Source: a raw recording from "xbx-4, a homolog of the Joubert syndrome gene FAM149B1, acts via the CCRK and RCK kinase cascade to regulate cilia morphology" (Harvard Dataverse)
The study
The authors film GFP-tagged XBX-4 in sensory cilia of live worms, wild type or dyf-18 mutant (DYF-18 is the worm CCRK kinase), and use kymographs to measure any particle movement.

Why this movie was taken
It is one of many recordings made to compare XBX-4 in amphid, phasmid and AWA cilia between the two genotypes. All recordings were deposited, including ones filed as not moving or discarded, so movement should not be assumed. This is a dyf-18 mutant tail, imaged at the phasmid cilia. Grey is XBX-4::GFP, expressed from the xbx-4 promoter (promoter and tag order inferred from the file name); dendrites and tissue autofluorescence may also show. Single plane, one channel (488 nm), 213 frames 0.301 s apart, 0 to 63.8 s, 0.133 µm per pixel (field about 68 µm wide). No stimulus is recorded; age, immobilisation and orientation are unknown. Light smoothing, fixed contrast with gamma 0.56, possible clipping of the brightest spots, no bleach correction. The stack was probably motion-aligned, so black edges and whole-image jumps or rotations can be artefacts.

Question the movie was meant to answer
Where is XBX-4::GFP in phasmid cilia of a dyf-18 mutant, and does any of it move along them during the recording?

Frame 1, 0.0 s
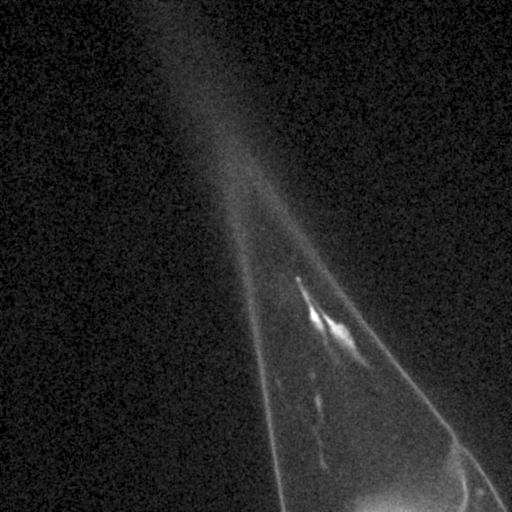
Two sensory neuron endings, probably PHA and PHB of one phasmid, hold XBX-4::GFP mostly at swellings around their ciliary bases. Each phasmid neuron sends a dendrite toward the tail tip that ends in a cilium, which glia enclose in a channel open to the outside. The tapering tail and the apparent anal fold and gut glow place posterior toward the tip, so the cilia point tailward.

In wild-type cilia, kinesin-II and OSM-3 carry IFT trains and cargo from the base outward, and dynein returns them. In other worm neurons, the CCRK kinase DYF-18 fully activates the MAK-family kinase DYF-5, and losing either lengthens cilia, partly through IFT and microtubule stability (PMC9391949). The recording tests where XBX-4 sits without DYF-18, and whether any of it travels.

Here one cilium is traced by weaker signal for about 4 µm beyond its bright base, ending in a small terminal spot roughly 5.3 µm from the centre of the basal core. The neighbour has a broader, elongated swelling, with a dimmer thread converging on the first cilium. The swellings may be distal dendrite and periciliary compartment, or enlarged proximal cilium; without a transition-zone marker I cannot separate these. Faint tails run back into dendrites; the beaded line further forward is unidentified. One frame cannot show whether the basal pool or tip spot is exchanging.

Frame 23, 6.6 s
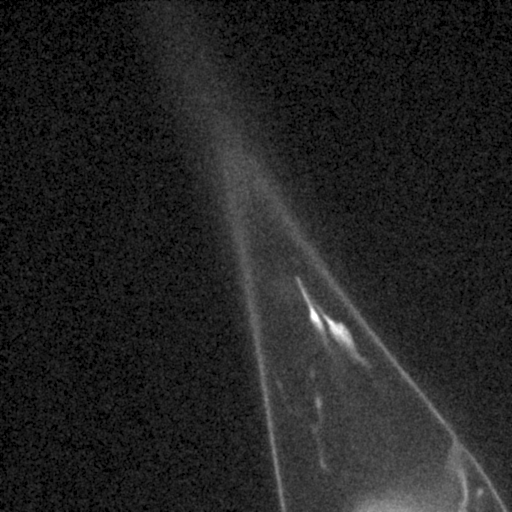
XBX-4::GFP keeps the same overall distribution over these 6.6 s: both basal swellings hold their shape and remain far brighter than the cilium beyond them. The bright pool is therefore a standing accumulation on this timescale, although a stable outline would also fit molecules swapping in and out unseen, and the first core is clipped.

In the traced cilium the terminal spot is hard to separate from the shaft at this instant, but averaged over the interval it is about 30% brighter than the stretch just behind it, and a thicker patch stays about 2.3 µm behind the tip. XBX-4 has therefore probably not left the tip; one noisy frame explains the missing spot. Outward IFT usually runs at roughly 0.5-1.2 µm/s and return transport in phasmid cilia at about 1.7 µm/s (PMC5331336), so a train could have crossed this cilium in either direction, yet I can follow none. The cuticle edges keep a constant width, which gives no sign of a focus shift.

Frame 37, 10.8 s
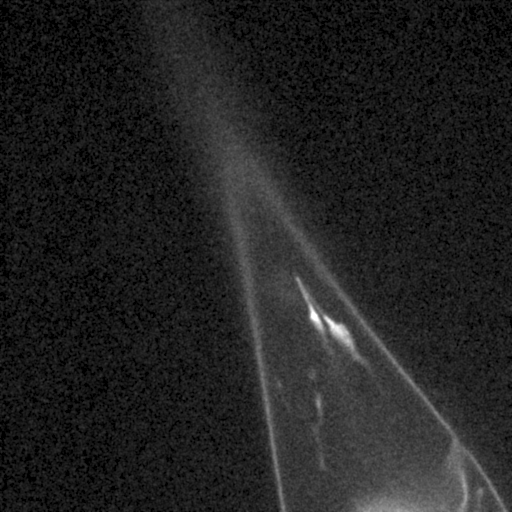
XBX-4::GFP stays concentrated in the same two swellings around the ciliary bases, with no visible net release into the cilia over these 4 s. The tip of the traced cilium brightens for about a second near 9 s, to some 20% above its usual level, and then settles back as a small persistent end. This change outlasts frame noise, so XBX-4 may be exchanging at the tip, but I can follow no particle arriving or leaving, and a slight bend of the cilium end through focus could do the same. The dendrites and cuticle edge do not change with it, so a focus shift of the whole tail is unlikely.

The neighbour's dim thread runs from its swelling to meet the traced cilium partway along. PHA and PHB cilia are known to lie side by side in their outer parts (PMC5331336), so the thicker stretch of the shaft is probably two overlapping cilia, rather than a cargo cluster in one. Signal there could then come from either neuron.

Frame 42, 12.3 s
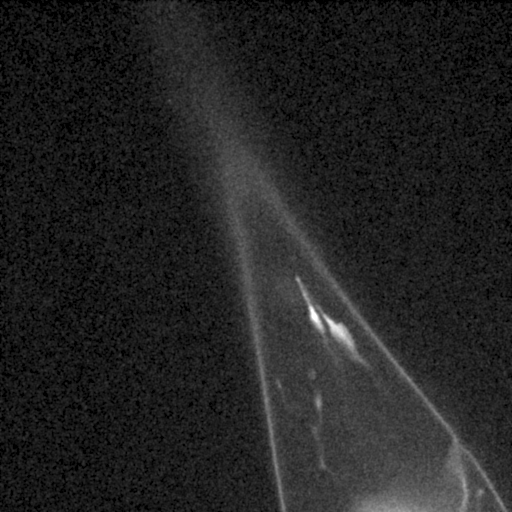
XBX-4::GFP stays held in both basal swellings over these 1.5 s, with no visible wave of protein leaving them. At usual outward IFT speeds a train would advance about 0.7-1.8 µm in this time, yet I can follow no spot moving along the traced cilium. That gives no support for transport of a bright cluster here, but small or dim trains could be lost in the noise and beside the bright base.

The traced cilium keeps its length, its small tip spot and its thicker stretch about 2.3 µm behind the tip, which again favours a small standing tip pool over a new delivery. The neighbour's thread keeps nearly the same brightness up to the merge, although single frames make it look separate near its outer end. Two overlapping cilia therefore remain the best reading of the thicker stretch; nothing here shows that the second cilium is short.

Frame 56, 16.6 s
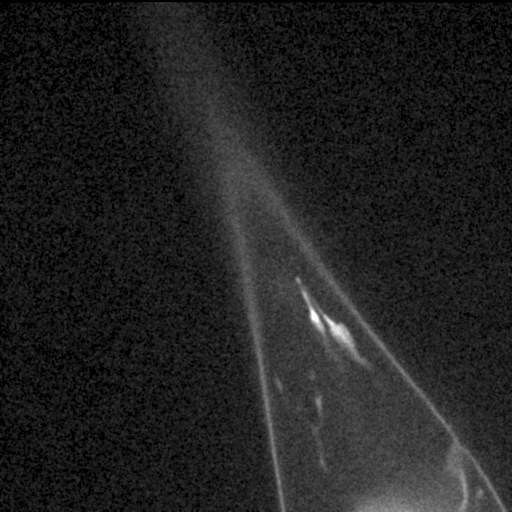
XBX-4::GFP remains pooled in both basal swellings, with no visible release into the cilia over these 4.3 s. Beyond the base, the signal in the traced cilium is uneven in the same way as before: a dim gap sets off the small tip spot, and a brighter stretch lies roughly 2.3 µm behind the tip. At usual IFT speeds a train could cover that distance one or more times, but I can follow no spot advancing or returning, so the two bright places are standing features of this cilium.

The neighbour's thread runs for about 3 µm from its swelling to the traced cilium's shaft, meeting it near that brighter stretch. Two cilia side by side in the shared glial channel could explain the brightness, and its forward edge might mark where the second one joins. In other work the two phasmid cilia overlap from roughly 3.5 µm beyond the base (PMC5331336), close to the 3 µm seen here.

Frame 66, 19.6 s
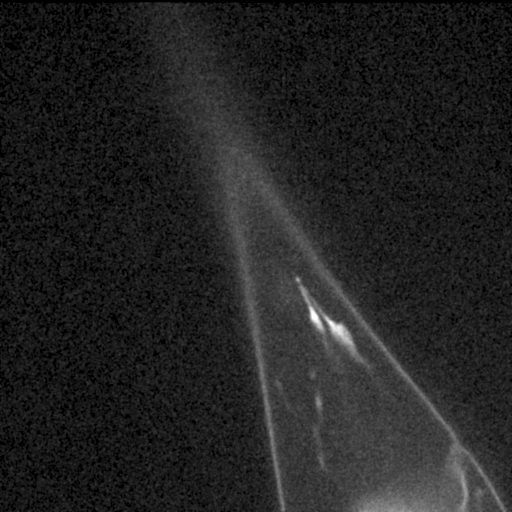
XBX-4::GFP is still held in both basal swellings, and neither visibly releases protein into its cilium over these 3 s. At usual outward IFT speeds a train could advance roughly 1.5-3.6 µm in that time, yet I can follow no spot along either shaft. The tip spot and the dim gap behind it stay in place, which favours a small, persistent tip pool, though molecules could still exchange within it unseen.

The brighter stretch behind the gap looks broader in this frame, but its average strength and place over the interval are unchanged. The neighbour's thread is slightly brighter and runs clearly beside the traced shaft, merging with it a little behind the gap. That supports two cilia lying together in the shared channel; past the merge I cannot tell them apart, so how far the second one reaches is unknown. The dendrites do not change beyond frame-to-frame noise.

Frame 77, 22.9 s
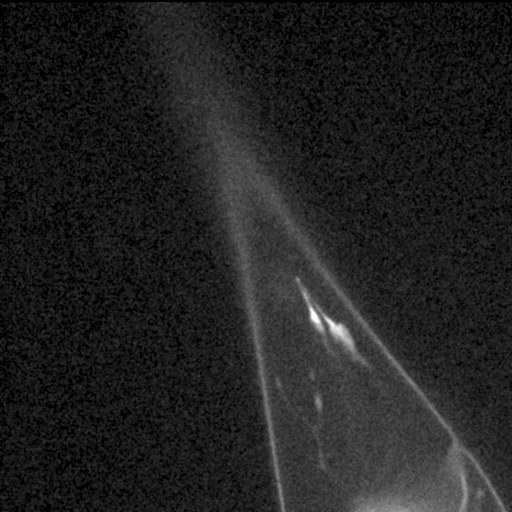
XBX-4::GFP remains pooled in both swellings, but the neighbour's cilium brightens briefly just beyond its base. Between about 20.2 and 21.1 s its thread gains up to 40% along a short stretch, first over the outer half and then closer to the swelling, and it is back to normal by 21.4 s. The order points inward, so this could be a small returning cluster of XBX-4. The brightest place shifts roughly 1.5 µm in 0.6 s, somewhat faster than the 1.7 µm/s known for return IFT in phasmid cilia (PMC5331336). It spans only three frames and happens once, so I treat it as a possible event and not as proof of transport. The tail did not shift during it and the first cilium's shaft did not brighten with it.

In the traced cilium the tip spot and the patch about 2.3 µm behind it stay in place. Their small differences are within frame noise, and the dendrites are unchanged.

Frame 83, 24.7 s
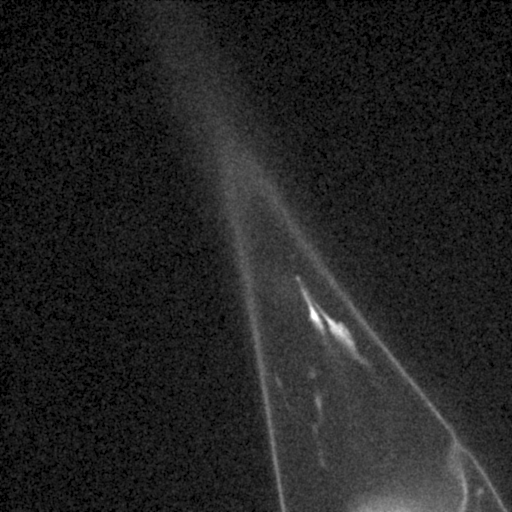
XBX-4::GFP stays held in both basal swellings over these 1.8 s, and neither visibly feeds a bright cluster into its cilium. A train at usual outward IFT speeds would have advanced roughly 0.9-2.1 µm, but I can follow no spot along either shaft. The tip spot is set off by a dim gap, in the same place as before. Its persistence there, without a visible delivery, fits a small standing tip pool better than arriving and departing cargo.

The neighbour's thread still runs from its swelling to the merge, so its cilium keeps its XBX-4. Neither dendrite brightens or fades by more than the noise between frames, so there is no sign that the tail is tilting or moving in depth. Exchange of single molecules or dim trains remains untested.

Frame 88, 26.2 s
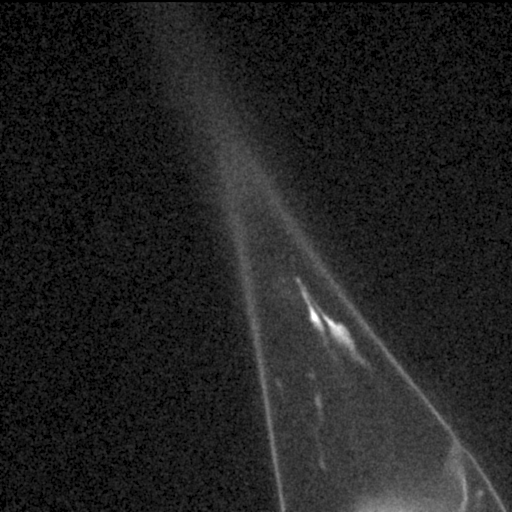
XBX-4::GFP remains pooled in both basal swellings over these 1.5 s, with no visible release into either cilium. The tip signal runs more smoothly into the shaft in this frame, and a thicker patch lies about 2.3 µm behind the tip. That patch has held its place since the start, so it is a standing local enrichment, or the place where the two cilia overlap, and not cargo that travels on. I can follow no spot between the base, patch and tip, though a dim train could still be missed.

The neighbour's swelling still leads into its cilium through a brighter proximal stretch. The thread beyond it is a little fainter and both dendrites are unchanged within noise, so nothing here calls for XBX-4 to have moved between these compartments within 1.5 s, or for a tilt of the tail.

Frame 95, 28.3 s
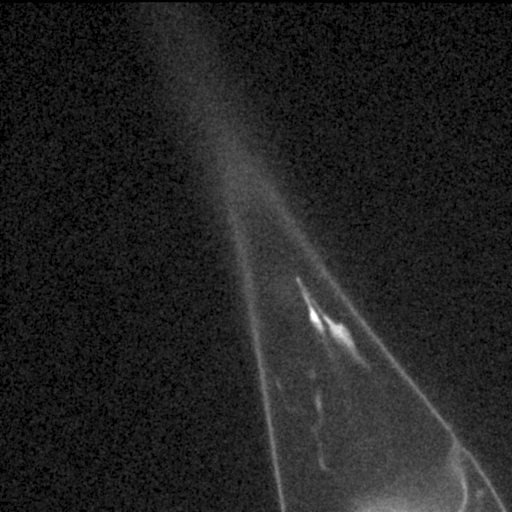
XBX-4::GFP stays pooled in both basal swellings over these 2.1 s, with no visible discharge into either cilium. A train at usual outward IFT speeds would have advanced roughly 1-2.5 µm, but I can follow no spot along the shafts. The traced cilium keeps its length and small tip spot. Its patch looks flatter in this frame, but remains present when the interval is averaged, centred about 2.5 µm behind the tip. The neighbour's thread lies slightly apart from that shaft before joining it, which still fits overlap of the two cilia as the source of the patch.

The unidentified beaded line further forward also looks more continuous, suggesting a thin process with varicosities, possibly a neurite, instead of separate particles. The dendrites keep their brightness within noise, so I see neither XBX-4 redistribution nor a general sharpening of the tail, though unseen exchange remains possible.

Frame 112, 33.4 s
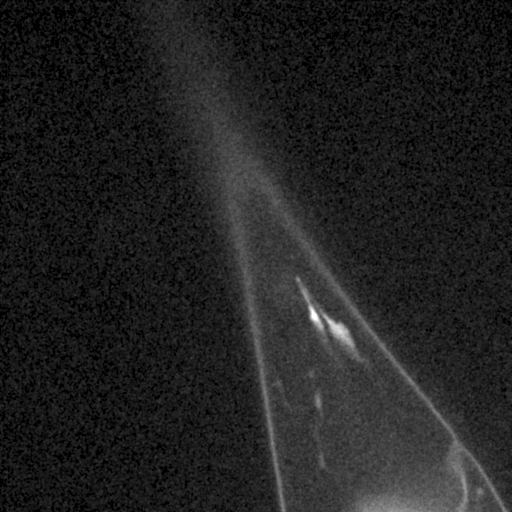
XBX-4::GFP is still stored in both basal swellings after another 5.1 s, long enough for a train at usual outward IFT speeds to travel roughly 2.5-6 µm, about half to all of the traced cilium. I can follow no spot leaving a base or returning from the tip, so bright, frequent XBX-4 trains look unlikely here, though faint or single-molecule movement could be missed.

The tip spot is again set off by a dim gap, and the shaft is thicker about 2-2.5 µm behind the tip, where a patch has stood throughout. The neighbour's thread and dendrite look fainter in this frame. The neighbour's swelling and both dendrites are all slowly dimming, by roughly 10-15% since the start, which points to bleaching and not to protein moving out. The main bead of the unidentified line keeps its position, giving no sign of cargo movement there either.

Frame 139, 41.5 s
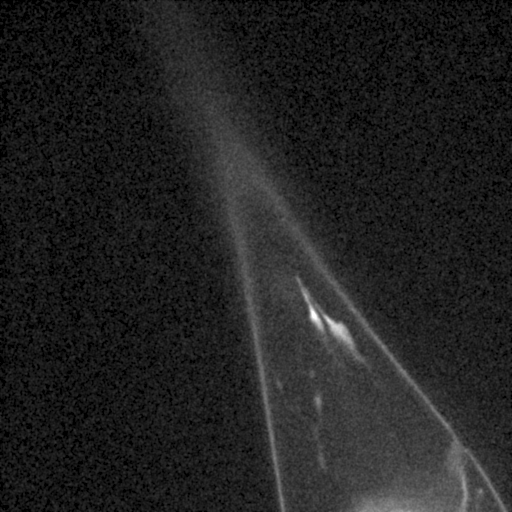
XBX-4::GFP remains stored in both basal swellings after a further 8.1 s, time for a train at usual outward IFT speeds to cover about 4-10 µm, most or all of the traced cilium. I can follow no spot leaving a base. Both pools dim slowly together with the dendrites, about 20% since the start, which fits bleaching; the accumulation itself stays put without DYF-18, although hidden turnover and dim trains remain possible.

The tip of the traced cilium is the one place that changes on its own. It brightens by about 20% near 36 s and falls to about 20% below its usual level by 40.6 s, while the cilium ends at the same place. A faint streak could be read as leaving the tip inward at roughly 0.7 µm/s, but it is no stronger than streaks that noise produces here. Exchange at the tip or a slight bend of the cilium end could both explain the swing. The patch about 2.3 µm behind the tip is still present, and the neighbour's thread still joins the shaft near it.

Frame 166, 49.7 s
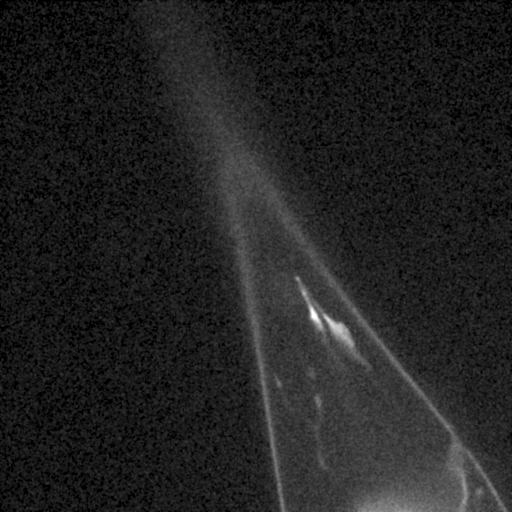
XBX-4::GFP stays stored in both basal swellings for another 8.1 s, time for a train at usual outward IFT speeds to travel about 4-10 µm, yet I can follow no spot leaving a base or returning. The basal signal, the neighbour's dendrite and the cilium continue a slow decline together, so bleaching explains it better than release. The accumulation still looks stable without DYF-18, though dim trains or molecular exchange could go unseen.

The tip spot is compact and bright again at the same cilium end, so its weakening at 41.5 s was not lasting loss. The shaft patch stands out about 2.3 µm behind the tip, in its usual place, which favours a standing local enrichment or cilium overlap over travelling cargo.

The neighbour's thread runs from its swelling to the traced shaft as before. Neither dendrite has gained signal, so I see no evidence of a depth change or tilt.

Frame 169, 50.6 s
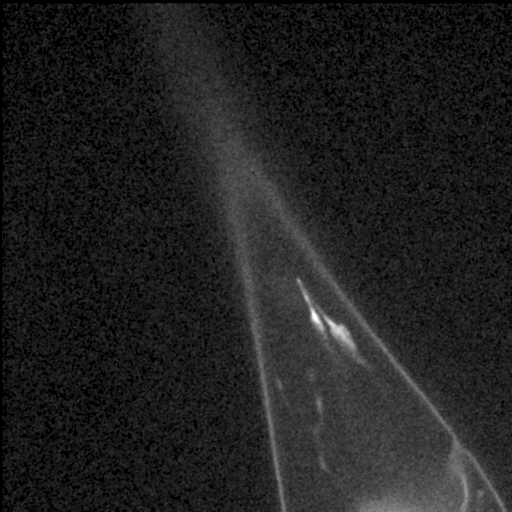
XBX-4::GFP stays held in both basal swellings over this 0.9 s, and neither visibly releases protein into its cilium. A train at usual outward IFT speeds would have advanced only about 0.5-1.1 µm.

In the traced cilium, the small bead looks like a longer streak centred slightly nearer the base, roughly 2.5-2.7 µm behind the tip. The tip spot is less rounded and grades into the shaft. A short return movement could shift the signal this way, but the patch's apparent centre scatters by about 0.3 µm from frame to frame throughout the recording, with no memory of the frame before, so this shift is within noise. It stays close to the standing enrichment, which the overlap of two cilia still explains best.

The first neuron's dendrite is slightly brighter and the neighbour's slightly dimmer. Both changes are about the size of frame noise, so they do not show a tilt of the tail or protein moving.

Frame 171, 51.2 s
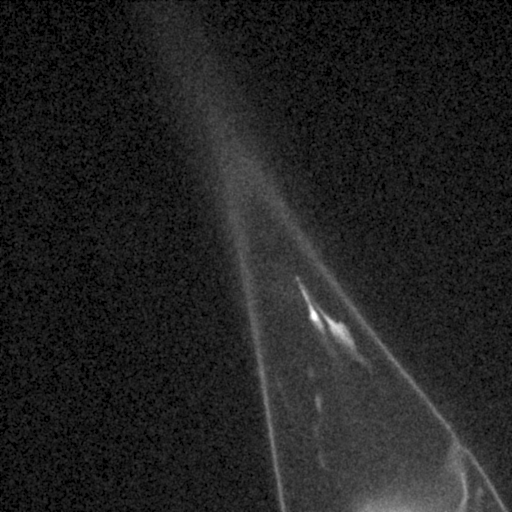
XBX-4::GFP stays in both basal swellings over these 0.6 s, too short for a train at usual outward IFT speeds to advance more than about 0.3-0.7 µm. The streak in the traced cilium stays at nearly the same distance from the tip, without continuing toward the base. This weakens the short return movement I considered at 50.6 s and fits a fixed enrichment or cilium overlap sampled through noise. The tip spot is again set off by a dim gap, with no visible delivery to it.

The first neuron's basal core looks rounder, but its signal does not visibly spread into the shaft, and clipping limits what its shape can tell us. The small differences in the two dendrites seen at 50.6 s have largely gone. Changes that appear and vanish within two frames fit noise better than XBX-4 redistribution or a moving tail, although unseen molecular exchange remains possible.

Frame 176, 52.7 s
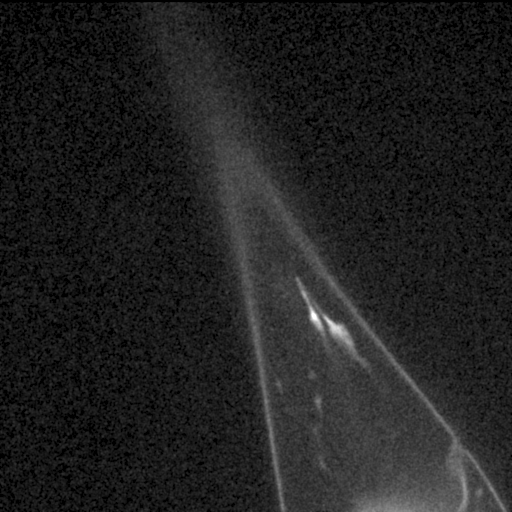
XBX-4::GFP stays in both basal swellings over these 1.5 s, with no visible discharge into either cilium. A train at usual outward IFT speeds would have advanced roughly 0.7-1.8 µm, but I can follow no spot along the shafts. The traced cilium has its brighter patch about 2.3 µm behind its tip, in the usual place, while the tip spot blends into the shaft at the same cilium end. The patch's fixed position favours local enrichment or cilium overlap over cargo passing through.

The neighbour's cilium appears to step from a bright proximal stretch to a much dimmer thread beside the traced shaft. That step could mark a real compartment boundary, but it was a smoother taper at 51.2 s, so I would not rely on it. Further forward, a faint, unidentified short process near the opposite body wall remains about as visible as before; it probably belongs to the same branching process as the beaded line. None of these dim structures changes enough to suggest XBX-4 redistribution or a depth change.

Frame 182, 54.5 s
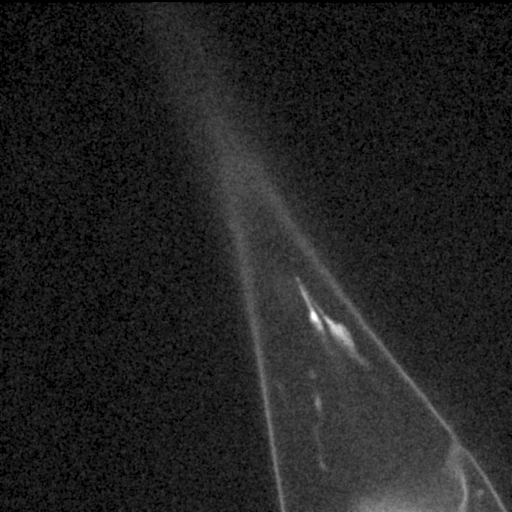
XBX-4::GFP stays held in both basal swellings over these 1.8 s, with no visible release into either cilium. The traced cilium's tip spot is separated by a dim gap again, although the tip is now some 15-20% below its usual brightness, and the patch behind it persists near its usual place. Cargo moving from patch to tip would need about 1.3 µm/s, slightly above the usual outward IFT range, and I can follow no spot between them. A dimming tip also does not fit an arrival. A persistent, slightly fluctuating tip pool and a fixed enrichment or cilium overlap remain more likely.

The neighbour's cilium still seems to step from bright proximal stretch to dim thread, but without a transition-zone marker this cannot be read as a compartment boundary. The short process by the opposite body wall is fainter in this frame, while both dendrites are unchanged within noise. I see no general focal shift and no XBX-4 redistribution.

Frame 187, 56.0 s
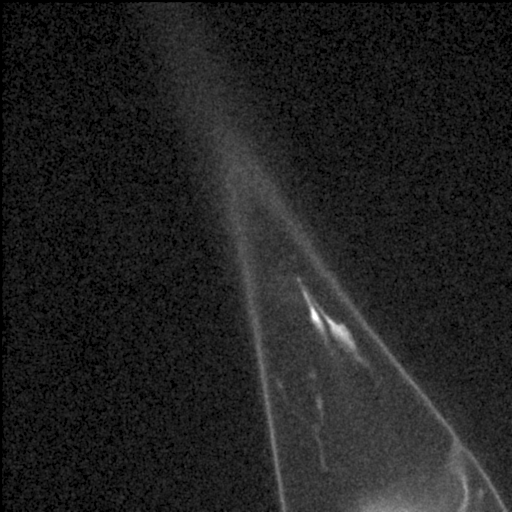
XBX-4::GFP stays held in both basal swellings over these 1.5 s, with no visible release into either cilium. A train at usual outward IFT speeds would have advanced roughly 0.7-1.8 µm, but I can follow no spot along the shafts. The traced cilium is brightest about 2.2 µm behind its tip, at the usual site, while a dimmer stretch leads to a small tip spot that has not moved. A fixed enrichment or cilium overlap still explains this better than passing cargo.

The neighbour's cilium now tapers smoothly from its swelling into a continuous thread that meets the traced shaft. The step at 52.7 and 54.5 s was therefore probably noise in a dim thread and should not count as a compartment boundary. The short process by the opposite body wall is visible again. The dendrites differ only within noise, so neither a depth change nor XBX-4 redistribution is needed.

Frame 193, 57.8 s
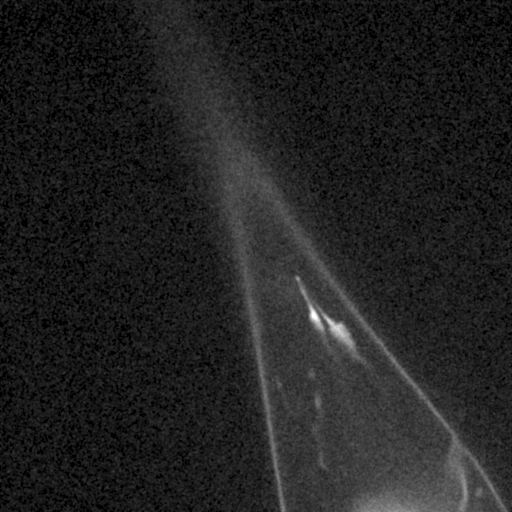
XBX-4::GFP stays held in both basal swellings over these 1.8 s, and neither visibly releases protein into its cilium. In the traced cilium, the patch looks smoother while the tip spot has become rounder and brighter, back to its usual level. Cargo going from patch to tip would need about 1.2 µm/s, the top of the usual outward IFT range, but I can follow no spot between them, and the patch remains present when the interval is averaged. A lasting tip pool whose signal fluctuates, and a fixed enrichment or cilium overlap, remain more likely than exchange between the two.

The neighbour's thread is fainter than at 56.0 s where it nears the merge. The loss is confined to a short outer stretch, is greatest at this one instant, and has no matching change in the swelling, so I would not read it as XBX-4 leaving that cilium. The dendrites differ only within noise, so a sloping focal change is not supported.

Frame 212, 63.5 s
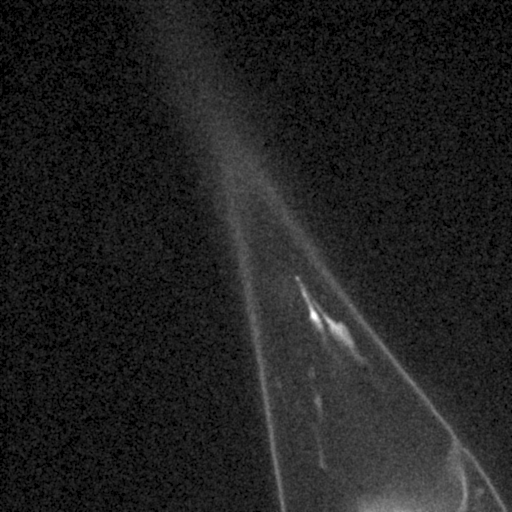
XBX-4::GFP ends the recording pooled in both basal swellings, with weaker signal along the cilia. In these 5.7 s a train at usual outward IFT speeds could cover about 3-7 µm, half the traced cilium or more, yet I can follow no spot convincingly leaving a base or returning. The patch about 2.3 µm behind the tip and the tip spot beyond a dim gap are both present. Seeing both together favours two standing sites over cargo shuttling between them. The neighbour's thread again reaches the merge, so its fading at 57.8 s was brief. Its swelling and both dendrites are now about a quarter dimmer than at the start, falling together as bleaching would make them.

Thus, without DYF-18, XBX-4 is still present in cilia, mostly near their bases, with no sustained, repeated transport resolved over about a minute. Dim trains, diffusion and hidden exchange remain possible, and any effect of losing DYF-18 needs wild-type comparison.

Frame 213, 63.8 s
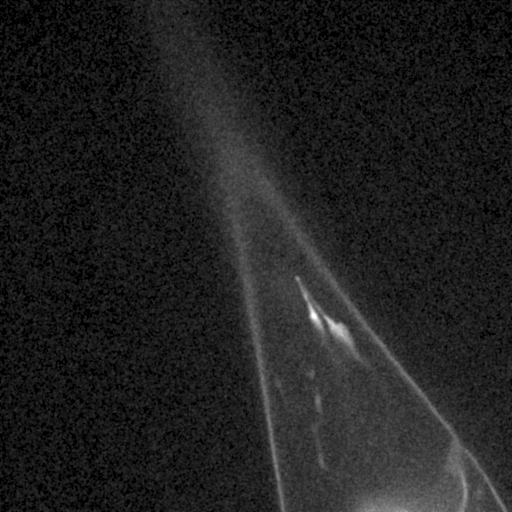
XBX-4::GFP shows no resolvable redistribution over this last 0.3 s, and both basal swellings keep their shape. A train at usual outward IFT speeds would advance only about 0.15-0.4 µm, close to the optical resolution, so this interval alone cannot test for transport. The patch in the traced cilium looks slightly longer and nearer the base, but its apparent centre scatters by about 0.3 µm between any two frames, so a shift that small is not evidence of return movement. A similar change at 50.6 s did not continue.

The tip spot stays at the same cilium end, and the neighbour's thread still reaches the merge. The dendrites differ only slightly. Such differences between successive frames are too quick and scattered for bulk protein redistribution, and support noise as the source of many earlier fluctuations. The picture remains mostly basal XBX-4 with a dimmer ciliary pool.

